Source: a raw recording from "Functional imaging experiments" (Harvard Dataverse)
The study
The authors image one mushroom body output neuron type (MBON03, MBON04 or MBON22) in tethered flies walking on an air-supported ball. There are 27 flies, each with five 5-minute trials: alone, before, during, and 1 h and 2 h after a second fly enters.

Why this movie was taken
It is trial 2 of 5 ("before") for one adult female Drosophila, inferred from the label "gro" to be group-housed; the second fly is in a waiting room, out of sight. The alone trial is this fly's control. MBON03 (MBON-beta'2mp) neurites express GCaMP6s and tdTomato. Three panels show one field: top, green, GCaMP6s (calcium); middle, GCaMP6s dF/F, black (0 or less) through purple and orange to pale yellow (2.5 or more), with F0 each pixel's 20th percentile and dim pixels damped; bottom, magenta, tdTomato, a calcium-insensitive structural marker. Single-plane two-photon, 0.311 µm/pixel, orientation unknown; 300 frames 1.00 s apart (0 to 300.6 s), each the mean of 8 raw frames. No timed stimulus; walking is not shown. Aligned on tdTomato and smoothed; exposed edges filled by reflection. Focal drift, deformation and bleaching are uncorrected, so changes shared with tdTomato may not be calcium. The authors excluded the first minute because the onset of laser scanning appeared to affect fluorescence. The recording was not chosen for what it shows and may be uneventful.

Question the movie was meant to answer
Does the GCaMP6s signal in MBON03 neurites change over this trial, where and when, and is any change separate from tdTomato?

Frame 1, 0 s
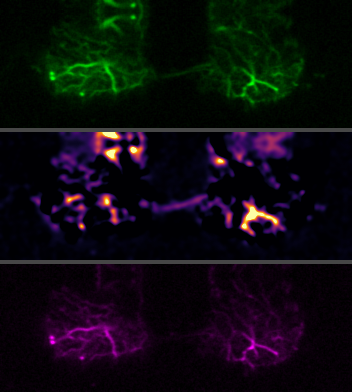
These are the neurites of MBON03, a mushroom body output neuron, one cell per hemisphere. From other work, it is glutamatergic, and its dendrites sample Kenyon cell axons in the β'2 compartment of the opposite hemisphere (PMC4273437), where dopamine neurons adjust those synapses with experience. Activating it together with related output neurons drives avoidance (PMC4416108). Calcium enters when synaptic drive depolarizes the neurites, so GCaMP6s reports activity, smoothed over about a second, while tdTomato shows which neurites lie in the plane. This trial probes ongoing activity in a walking fly before she meets another, when internal state, movement or odour could drive the cell.

The neurons form two branched arbors either side of a nearly empty midline, linked by one thin neurite, which fits cells that send their processes across the midline. dF/F is already high in the stout star-shaped branch of one arbor, patchy along the main branches of the other, and modest in the link. Those stout branches are also strong in tdTomato, so their dF/F could mean they are simply better focused now than later. Short processes at the upper margin are bright in GCaMP6s but faint in tdTomato; that may only mean the two reporters are unequally distributed along the cell, so it is not evidence of activity, and edge filling seems to mirror them. Laser onset could also raise this first reading, so a resting level cannot be set yet.

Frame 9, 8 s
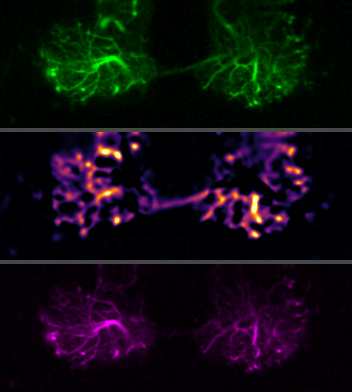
The brain probably shifted in depth, so the imaging plane now cuts a different set of MBON03 branches. For about the first 5 s both arbors hold steady, with no sign of a calcium transient in the neurites. Then, within 2 to 3 s and passing through a blurred mix, both arbors change together: the star-shaped branch gives way to a straight trunk, and a thick curved branch and many fine twigs appear in the other arbor. tdTomato shows the same new branches, and neurites do not regrow this fast. Most of the widespread dF/F rise therefore marks newly focused neurites, which strengthens the focus explanation for the star's earlier high value. A bout of movement by the fly could displace the brain, but walking is not shown.

The crossing neurite stays in the plane. Its dF/F rises only at its two ends, where it nears the arbors, and its middle part is no brighter than before. Activity in one neurite should not brighten the ends alone, so a change in how the plane cuts it is likelier than calcium.

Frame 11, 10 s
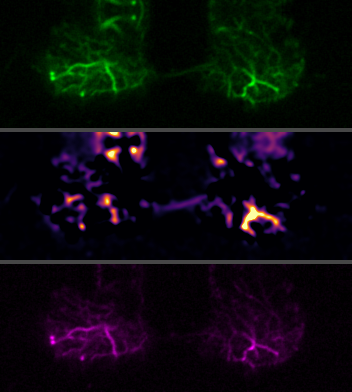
The brain appears to have settled back to about its starting depth, returning the original set of MBON03 branches to the imaging plane. The arbors hold still until 9 s, then both switch within about one frame: the star-shaped branch replaces the straight trunk, and the thick curved branch and its twigs give way to the earlier forked branch. tdTomato shows the same switch, so the widespread fall in dF/F is mostly neurites leaving focus rather than calcium leaving the cells. A displacement that reverses in seconds fits a movement by the fly; a contraction of proboscis or body muscles is a guess at its source, since neither is shown.

The star's high dF/F returns with it, so laser onset alone cannot explain its first reading. The crossing neurite is now dimmer than at the start, from about 0.6 to 1.0 dF/F down to 0.4 to 0.6, with tdTomato only slightly lower. The fading effect of laser onset or a slightly different depth could explain that. Short processes at the upper margin dim at 8 s and partly recover now in both reporters, so they follow focus and show no transient of their own.

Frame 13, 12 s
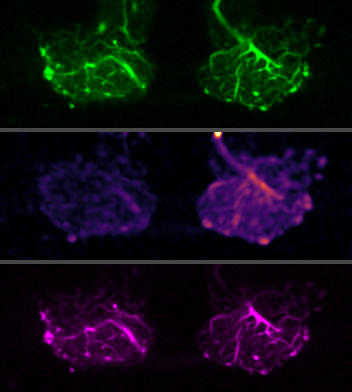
The brain has shifted in depth again and farther than before, so MBON03 is now sampled at a third level. At 11 s the straight trunk and thick curved branch seen at 8 s return briefly; by 12 s a stout trunk fed by a thick neurite, perhaps the primary neurite or axon, dominates one arbor, and an oblique branch lies in the other. The crossing neurite leaves the plane. tdTomato confirms these branches, so their appearance is not a calcium event.

dF/F now follows each arbor smoothly, without dark gaps, suggesting that F0 was set near this depth. That would explain the star's extreme values as a mismatch, and the return at 10 s was only transient, not settling.

The arbor with the trunk has clearly higher dF/F than its partner, although both are sharp in tdTomato. Stronger calcium on that side is possible, but slight tilt or the laser-onset effect could also explain it.

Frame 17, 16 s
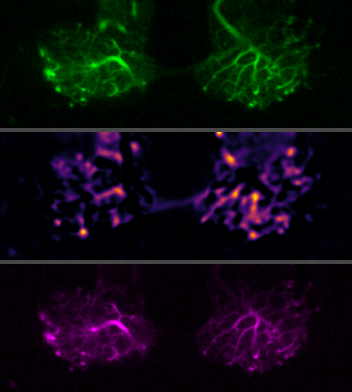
MBON03 shows no clear calcium transient here; the brain keeps moving in depth, so its neurites pass through the plane in steps. Both arbors hold for a second, then by 14 s the stout trunk gives way to slimmer radiating branches. At 16 s a second step brings a looped fork into that arbor and returns the crossing neurite. tdTomato shows the same new branches, and F0 set near the 12 s depth would explain why dF/F breaks into hot branches and dark gaps. The crossing neurite's return suggests a move partway back toward earlier levels.

Between 12 and 13 s, with the branches unchanged, GCaMP6s dips by about 4% in both arbors. tdTomato falls by 2 to 4% at the same time, so slight defocus or bleaching explains the dip better than falling calcium. The thick neurite stays strong in GCaMP6s but faint in tdTomato throughout, which may reflect how the two reporters distribute rather than calcium, so it is not evidence of activity.

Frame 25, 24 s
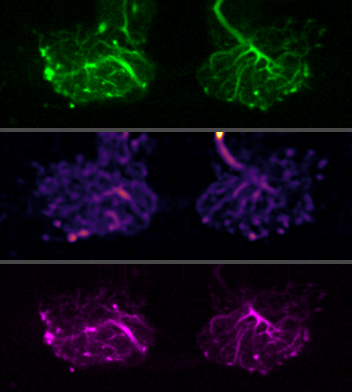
MBON03 again shows no calcium transient that stands apart from tissue movement. The brain slides back toward the 12 s depth, in one step and then a slow drift. The looped fork and crossing neurite stay in the plane until 19 s. By 20 s a stout trunk with radiating branches replaces the fork, and the crossing neurite fades. tdTomato shows the same trunk, so focus explains the change.

Through 24 s, dF/F loses most of its hot spots and gaps and settles to a low, fairly even level in both arbors, supporting the idea that F0 was set near this depth. The trunk-side excess seen at 12 s has largely gone, so it was probably not a lasting difference in activity, though the planes may not match exactly.

The thick neurite's dF/F declines from 20 s while it stays in view; falling calcium or slow drift could explain this, and its tdTomato is too faint to decide. A thin neurite now enters the other arbor, perhaps its counterpart, also with little tdTomato, consistent with unequal reporter distribution.

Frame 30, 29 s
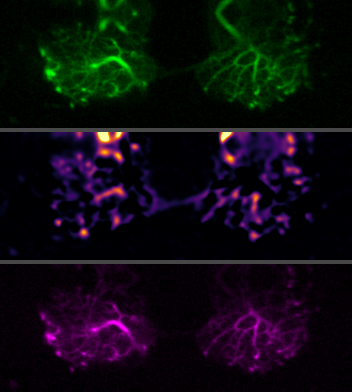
MBON03 stays quiet for about 4 s, then the brain jumps in depth again. Through 28 s the same branches stay in focus, and dF/F drifts down to a low, even level by 26 to 27 s, most clearly in the arbor opposite the trunk, with little matching change in tdTomato. The pattern at 28 s resembles that at 24 s but is dimmer, so a small calcium decline is possible, though the fading effect of laser onset, bleaching or residual drift could also explain it.

The thick neurite's dF/F dips at 26 to 27 s and recovers at 28 s, in step with a branch in the opposite arbor, which makes slow drift likelier than the falling calcium considered at 24 s.

Within one frame, at 29 s, the looped fork and crossing neurite return, as at 16 s. tdTomato shows the same fork, so the hot branches and dark gaps mark displaced neurites rather than a calcium transient. The repeat suggests the brain moves between a few preferred depths, perhaps as the fly changes posture.

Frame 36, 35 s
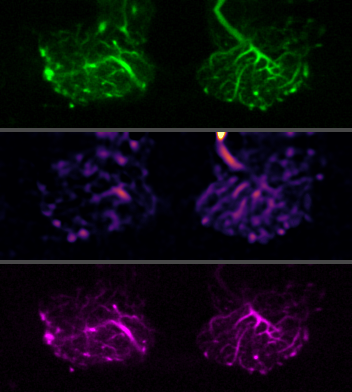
The trunk-side MBON03 arbor may be starting a small calcium rise as the brain comes to rest. Within a second of the last jump the brain moves back, so the looped fork and crossing neurite stay in the plane only briefly, and the neurites then hold nearly still from 30 to 35 s. The fork gives way to a short trunk with radiating branches that are equally sharp in tdTomato. Their dF/F is modest and finely patterned, between the even level before the jump and the hot, gapped pattern at 29 s, so this depth probably lies between those two.

While the branches hold, GCaMP6s in the trunk-side arbor climbs each second from 31 to 35 s, by about 10% in all, with tdTomato unchanged. The partner wavers and ends lower at 34 to 35 s, and the thick neurite falls after 33 s. Increasing synaptic drive to one neuron could do this. A trace of the crossing neurite's dF/F at 33 s points to slight drift toward the 29 s plane, though drift should affect both arbors. The rise is still too small to count as activity by itself.

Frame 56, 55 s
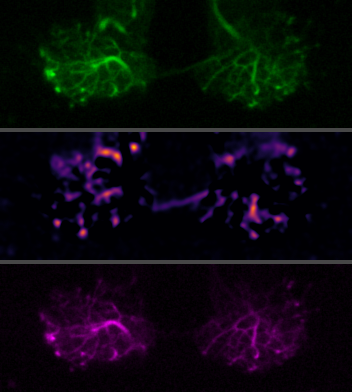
The trunk-side MBON03 arbor gives the best sign yet of a calcium transient. Its GCaMP6s continues the climb that began near 31 s, steepens at 37 s and peaks at 38 s, about 25% above its level at 33 s, while the opposite arbor falls slightly. tdTomato in the same arbor also rises, by about 13%, so better focus supplies part of the gain. The plane at 27 s matches 38 s closely in tdTomato, in both pattern and brightness, yet GCaMP6s is 21% higher at 38 s and 8% lower in the partner. A focus shift should not do that, whereas depolarization of one neuron could. The thick neurite gains only about 5% after 35 s, in step with its faint tdTomato, so it adds no evidence. The trigger is unknown; side-specific synaptic input is possible, and slight tilt is not excluded.

The fall begins by 40 s, but a depth shift at 40 to 41 s hides its course, and GCaMP6s is low by 48 s. This makes brief activity a likelier reading of the similar excess at 12 s, and laser onset a poor explanation for this one, although it lies in the first minute that the authors excluded.

At 55 s, within one frame, the brain jumps again: the fork and crossing neurite return, tdTomato changes likewise, and the gapped dF/F reflects displaced neurites.

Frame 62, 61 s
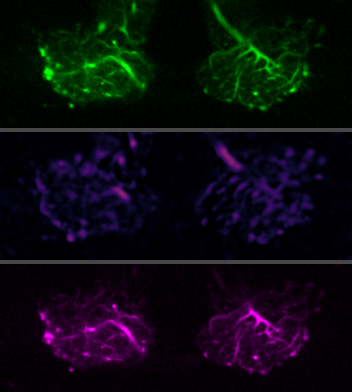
MBON03 shows no calcium transient that stands apart from movement; the brain is returning toward the depth where dF/F is even, with one fast step followed by slow creep. Both arbors hold through 56 s. At 57 s the looped fork gives way to a trunk with radiating branches and the crossing neurite almost disappears, with tdTomato redrawn the same way. From 58 to 61 s the branches shift only slightly while hot spots fade and dark gaps fill, most clearly around the trunk. One activity change would not both raise and lower neighbouring neurites, so drift explains this better. A quick posture change followed by slow tissue relaxation could produce the two phases, but this is a guess.

The thick neurite's dF/F falls steadily from 57 s, as does a stout branch in the opposite arbor. Its similar decline after the 20 s step was therefore probably drift too, rather than falling calcium. The authors' excluded first minute ends here, so laser onset should matter less from now on.

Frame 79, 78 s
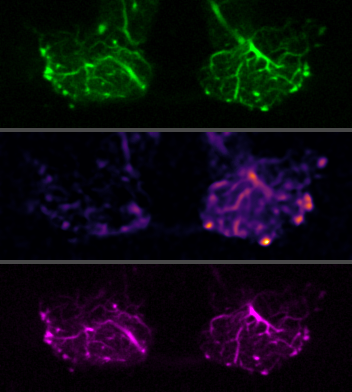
The trunk-side MBON03 arbor probably has another calcium rise at the end of this interval, though the brain moves in depth before it peaks. At 76 to 77 s its GCaMP6s is already climbing through twigs and branches, by about 20% since 75 s with tdTomato up about 11%, while the thick neurite is still in the plane. At 78 s the trunk is redrawn and dF/F is highest, about 28% above 75 s in GCaMP6s against 15% in tdTomato. The small swellings along the outer margin and the trunk base are the hottest parts, but they gain almost as much in tdTomato (swellings about 2.5-fold against 2.7-fold), so they mark displacement and not local activity. The opposite arbor loses a few percent although its branches also shift. This resembles the one-sided rise at 38 s and comes after the laser-onset minute, so synaptic drive to one neuron is plausible. Unlike at 38 s, the thick neurite dims in both reporters as it leaves focus, so tilt remains possible.

Before that, MBON03 shows mainly drift. At 63 s and again at 67 s dark gaps and a trace of the crossing neurite mark small depth excursions, the first reversed within a second and the second largely by 70 s. A slight, fairly even rise at 64 s is too small to call.

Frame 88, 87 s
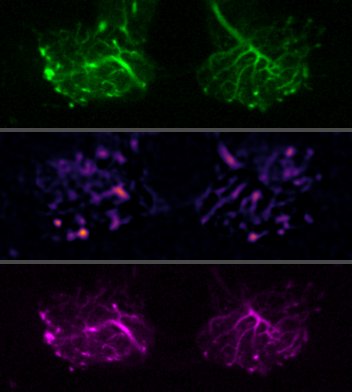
The trunk-side MBON03 arbor is probably coming down from the rise at 78 s, but movement hides much of the fall. At 79 s the plane is unchanged and GCaMP6s is about 4% lower, with tdTomato 2% lower. By 80 s the brain has shifted: the stout trunk gives way to radiating branches, the thick neurite is back in view, and the hot marginal swellings drop away. The swellings lose about 60% in both reporters, so their high dF/F was mostly focus.

From 80 to 86 s tdTomato keeps nearly the same branches. dF/F flickers, with the same spots in both arbors strengthening at 80 and 82 s and weakening at 81 s, which suggests small depth jitter. Beneath this, trunk-side GCaMP6s falls by about 10% by 86 s and tdTomato by about 3%, as expected if calcium is being cleared after a depolarization, although slow drift could contribute.

At 87 s dark gaps open in the trunk-side arbor while hot spots sharpen in its partner, and traces of neurite appear at both inner margins. This looks like another depth or tilt change starting, rather than activity switching sides.

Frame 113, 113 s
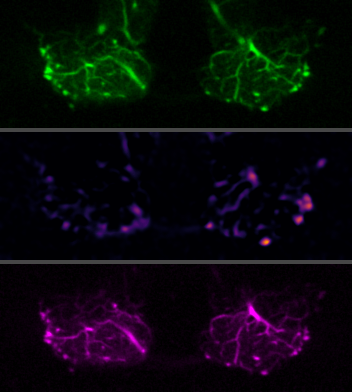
Both MBON03 arbors probably share a modest calcium rise between two depth excursions. The plane change seen at 87 s has reversed by 91 s, when dF/F is smooth again and somewhat higher in the trunk-side arbor and its thick neurite than in the partner. At 96 s both reporters dim and the crossing neurite appears, so that drop is mostly movement.

From 101 to 109 s tdTomato keeps nearly the same branches and brightness, yet GCaMP6s climbs from 102 s and stays high from 103 to 105 s, by about 15% in the trunk-side arbor and 10% in its partner, then falls back partway by 109 s. Unlike the rise at 38 s it is nearly equal on the two sides, so synaptic drive shared by both neurons is the simplest reading, though slight drift cannot be excluded. The thick neurite rises too, but its faint tdTomato rises with it.

By 113 s the plane has moved again: tdTomato shows different branches, the thick neurite dims and a faint crossing process appears lower than at 96 s, so this may be a different level. The hot swellings at the outer margin also brighten in tdTomato, so they do not show local activity.

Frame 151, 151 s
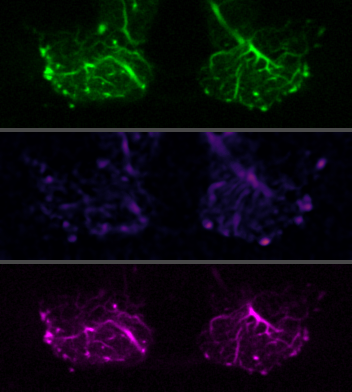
Both MBON03 arbors probably share calcium rises at 125 and 149 to 151 s, with a short trunk-side rise between them at 128 to 130 s. From 113 to 119 s the gapped pattern eases, after a brief return of the crossing neurite near 116 s, as the plane moves back toward the depth where dF/F is even. From 119 to 125 s dF/F then climbs evenly through twigs and neuropil, and GCaMP6s gains about 15 to 18% in each arbor with no gain in tdTomato, as shared synaptic drive could produce.

At 128 to 130 s the partner falls while the trunk-side arbor stays high. The hot swellings and trunk base return with displaced branches in tdTomato, but at 129 s GCaMP6s is about 20% higher than at 113 s, when tdTomato was nearly the same, so one-sided activity probably adds to the movement. dF/F is very low in both arbors by 138 s. At 145 s hot segments and gaps, with tdTomato branches shifted, mark another depth excursion.

At 148 to 149 s dF/F rises in both arbors together, and at 151 s both are still about a fifth above 138 s in GCaMP6s, with tdTomato within 5%. This rise is therefore not one-sided like that at 38 s. The thick neurite is clearer in both reporters, so focus contributes there.

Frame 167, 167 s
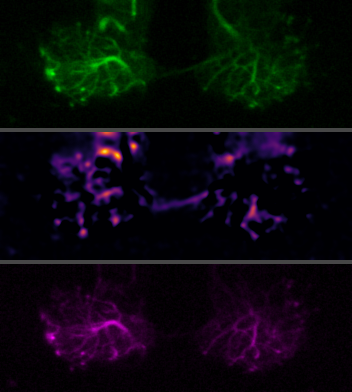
Both MBON03 arbors finish their shared calcium rise here, before the brain jumps in depth again. By 154 s GCaMP6s has fallen about 10% in each arbor, with tdTomato down 1% on the trunk side and 4% in the partner, as expected when depolarization ends and calcium is cleared. The trunk-side arbor is nearly dark by 159 s, after a brief depth excursion at 158 s with hot spots and a trace of the crossing neurite. Its trunk dims in tdTomato at 159 and 162 s, so defocus contributes there. At 164 s, however, its branches are about as sharp as at 151 s and GCaMP6s is 23% lower with tdTomato 4% lower, which supports a real rise at 151 s.

The partner rises again by about 10% from 156 to 159 s while its tdTomato is steady. That is a possible small calcium rise on its side alone, but it coincides with the depth excursion.

The thick neurite's dF/F weakens by 162 s and recovers at 164 s, with its faint tdTomato in step, so this looks like depth rather than activity spreading along the cell.

At 167 s the looped fork and crossing neurite return and the partner shows a stout arched branch. tdTomato is redrawn likewise, so the hot spots and gaps mark displaced neurites.

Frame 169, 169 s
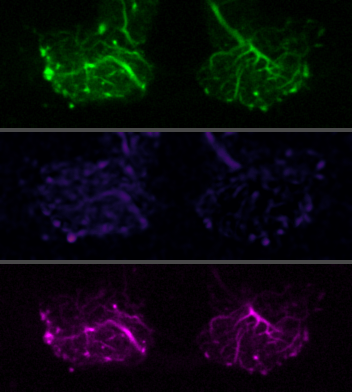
The brain snaps back to the depth where MBON03 dF/F is low and even, so the excursion seen at 167 s lasted only about one second. By 168 s the crossing neurite has left the plane, the looped fork has given way to the trunk with radiating branches, and the partner's arched branch has become a longer oblique one. tdTomato is redrawn the same way, so the lost hot spots are displaced neurites rather than calcium being cleared.

Between 168 and 169 s the branches barely change, while dF/F fades in the thick neurite, part of the partner's oblique branch and several marginal swellings. This fits the fast step and slower settling seen after 57 s, probably tissue relaxation.

The trunk-side arbor shows no clear calcium rise after this movement, so a depth jump does not by itself produce its one-sided signal. The partner is diffusely higher at 169 s, with GCaMP6s about a fifth above its level just before the jump and tdTomato about the same. A small calcium rise on that side is possible, but the plane has not fully returned, so residual depth or tilt could also explain it.

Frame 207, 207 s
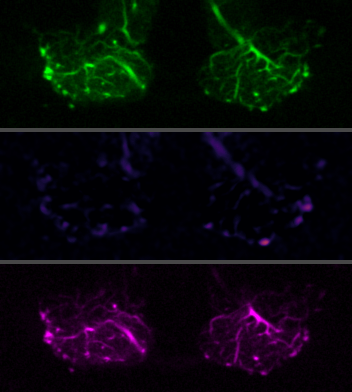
Both MBON03 arbors probably share a modest calcium rise at 181 to 190 s, on top of small depth excursions to opposite sides of the depth where dF/F is even. The partner first stays a little high to about 175 s, then both arbors fall to a low at 179 s. From 179 to 183 s GCaMP6s climbs by about a fifth in each arbor, while tdTomato keeps the same main branches and changes by only a few percent. Shared synaptic drive could do this. The partner stays high to 190 s and falls by 192 s.

Movement shapes the details. At 182 s the base of the trunk and the marginal swellings are hot, the thick neurite fades, and a faint low crossing process appears, as at 113 s; the swellings brighten about equally in tdTomato, so they are displaced neurites. At 188 s the even pattern is back. At 194 s the thick neurite and a different part of the partner's oblique branch become hot, while a trace of crossing neurite lies higher, as at 96 s, and dark gaps open in both arbors.

By 201 s diffuse dF/F has almost gone from both arbors, with tdTomato little changed, so lower ongoing calcium is plausible. At 207 s the thick neurite and trunk brighten without the twigs or neuropil, so slight refocusing is likelier than depolarization.

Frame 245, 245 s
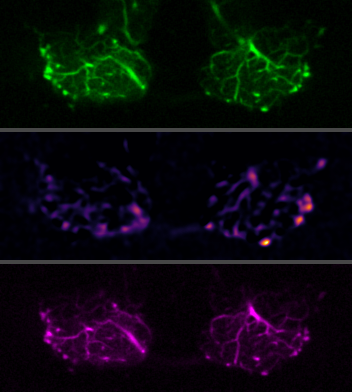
Both MBON03 arbors probably share calcium rises at 229 to 232 s and, more clearly, at 240 to 243 s, among repeated depth excursions. At 220 s dF/F nearly vanishes from both arbors, although tdTomato keeps the same main branches. By 232 s a faint, diffuse signal fills twigs and neuropil on both sides. After a dip at 236 to 238 s it returns at 239 s and strengthens to 242 to 243 s, when GCaMP6s in the partner is over 25% above its level at 236 s with tdTomato up about 5%. The trunk-side arbor gains less, about 5 to 10%, with tdTomato steady or slightly lower. Shared synaptic drive, this time stronger in the partner, could do this, though drift may contribute. Because the signal recovers, bleaching alone cannot explain the low levels at 201 and 220 s.

Hot marginal swellings and a hot trunk base appear at 226 s, fade by 239 s and return more strongly at 245 s. By then dark gaps open, the thick neurite dims and the low crossing process reappears, as at 113 and 182 s. The same spots brighten in tdTomato, so this is probably the same displacement rather than local activity.

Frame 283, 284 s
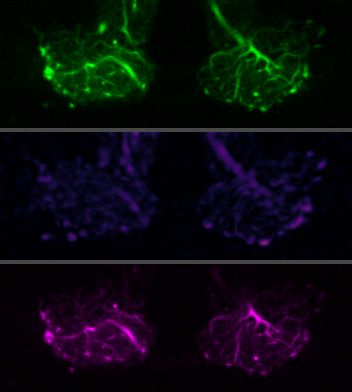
The trunk-side MBON03 arbor probably has a modest calcium rise from 276 to 282 s, and perhaps a briefer one at 270 s, while the brain keeps moving between two depths. The gapped pattern of 245 s eases by 258 s as the thick neurite and diffuse neuropil signal return, partly reappears at 264 s, and is back at 277 s with the low crossing process. tdTomato keeps the same main branches, so this looks like repeated small displacement, perhaps postural. Both arbors dip near 261 s, and at 268 s a brief excursion the other way redraws the branches.

At 270 s, dF/F is raised through the thick neurite, twigs and neuropil of the trunk-side arbor, weakly in its partner. From 276 s its GCaMP6s climbs again, reaching about 20% above 274 s at 280 s with tdTomato up only 4%, while the partner gains about 10% and wavers. The excess spans the displaced plane at 277 s and the even plane at 280 s, when it fills the trunk, twigs, neuropil and thick neurite, so depth alone is a poor explanation. Stronger synaptic drive to one neuron fits, though tilt is not excluded.

By 284 s both arbors are low and even, with side branches of the trunk sharper in tdTomato, so the plane is back near the F0 depth and the rise has mostly ended.

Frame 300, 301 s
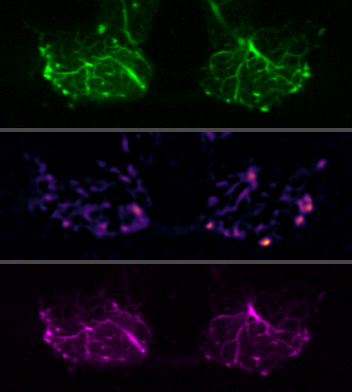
MBON03 ends the trial with no calcium transient separable from movement; the brain makes two more excursions to the depth seen at 245 and 277 s. By 287 s the hot marginal swellings, hot trunk base and dark gaps are back in both arbors, and they persist at 290 s. At 292 s both arbors are low and fairly even. The pattern then returns, through a partly gapped state at 295 s with the thick neurite still visible, to a strong form at 301 s. By then tdTomato shows the trunk base and its side branches redrawn, and the low crossing process is faintly present. The same spots light up each time, and they brighten in tdTomato too, as expected for displaced neurites, perhaps with posture.

The hot trunk base at 277 s therefore came mostly from depth. The wider trunk-side signal at that time persisted into the even plane at 280 s, so it is not explained away by this.

Over the trial, the trunk-side rises at 38 and 78 s remain the best candidates for activity in one neuron, with smaller ones at 129 and 280 s and several weak rises shared by both arbors, all without a known trigger; most other dF/F change follows movement.

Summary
MBON03 collects Kenyon cell input in β'2, where dopamine neurons tune the synapses; from other work, its dendrites lie in the opposite hemisphere (PMC4273437) and activating it with related output neurons drives avoidance (PMC4416108). GCaMP6s reports calcium as these neurites depolarize. Here two arbors, probably one cell each, stayed mostly at low, fairly even calcium signal, while the brain moved repeatedly in depth. Large jumps brought the crossing neurite and different branches into the plane at 0 to 11, 16 to 19, 29, 41, 55, 96 and 167 s; smaller excursions recurred later, often at 245 to 301 s. tdTomato was redrawn with these moves, so most hot and dark dF/F patches are displaced neurites. Against this, the trunk-side arbor brightened alone at 38 and 78 s, and less at 129 and 280 s, and both arbors rose together weakly at about 104, 125, 150, 183 and 242 s. No trigger is known.

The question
Partly. GCaMP6s signal changes throughout, but most change is shared with tdTomato branch patterns and so reflects depth. The best separate rises are in the trunk-side arbor. At 38 s GCaMP6s is 21% higher than at 27 s, when tdTomato was almost identical, though this falls in the first minute that the authors excluded. At 78 s it is about 25% above planes with similar tdTomato patterns, against about 6% for tdTomato. The hot marginal swellings and trunk base at 78 s are matched in tdTomato, so only the arbor-wide excess counts. The rises near 104 and 150 s appear in both arbors, by 10 to 20%, with tdTomato nearly steady. The thick neurite's dF/F generally follows its faint tdTomato and does not help. Similar small shared fluctuations occur in this fly's alone trial, so nothing here can be tied to the waiting fly. Tilt and residual drift prevent a firm answer.

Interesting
1. One arbor rises while its partner stays low (38, 78 s). The two MBON03 neurons may receive different drive, perhaps linked to turning or lateralized input. Moderately sure. Test with fast volumetric imaging, tdTomato-matched depths and recorded walking; GCaMP-free controls would expose tilt.

2. Apart from those events the two arbors tend to fluctuate together (correlation about 0.5 between planes matched on tdTomato, here and when alone). Shared Kenyon cell or state-dependent drive could do this, but so could motion that matching misses. Unsure. Test as in point 1, with both neurons in one volume and a second calcium-insensitive marker.

3. The brain revisits similar depths, with fast steps sometimes followed by slow settling (57, 168 s). Posture, proboscis or gut contractions could pull it, followed by tissue relaxation. Sure of the recurrence, unsure of the cause. Test by filming the proboscis, abdomen and legs, or immobilizing the proboscis.

4. The thick neurite and upper crossing neurite are much fainter in tdTomato than in GCaMP6s, relative to the arbors, while a lower crossing process is the reverse. The reporters may be distributed unequally along the cell, or the lower process may belong to another structure. Sure of the mismatch, unsure why. Test with cytosolic tdTomato, anti-GFP staining and a ratiometric calcium sensor.

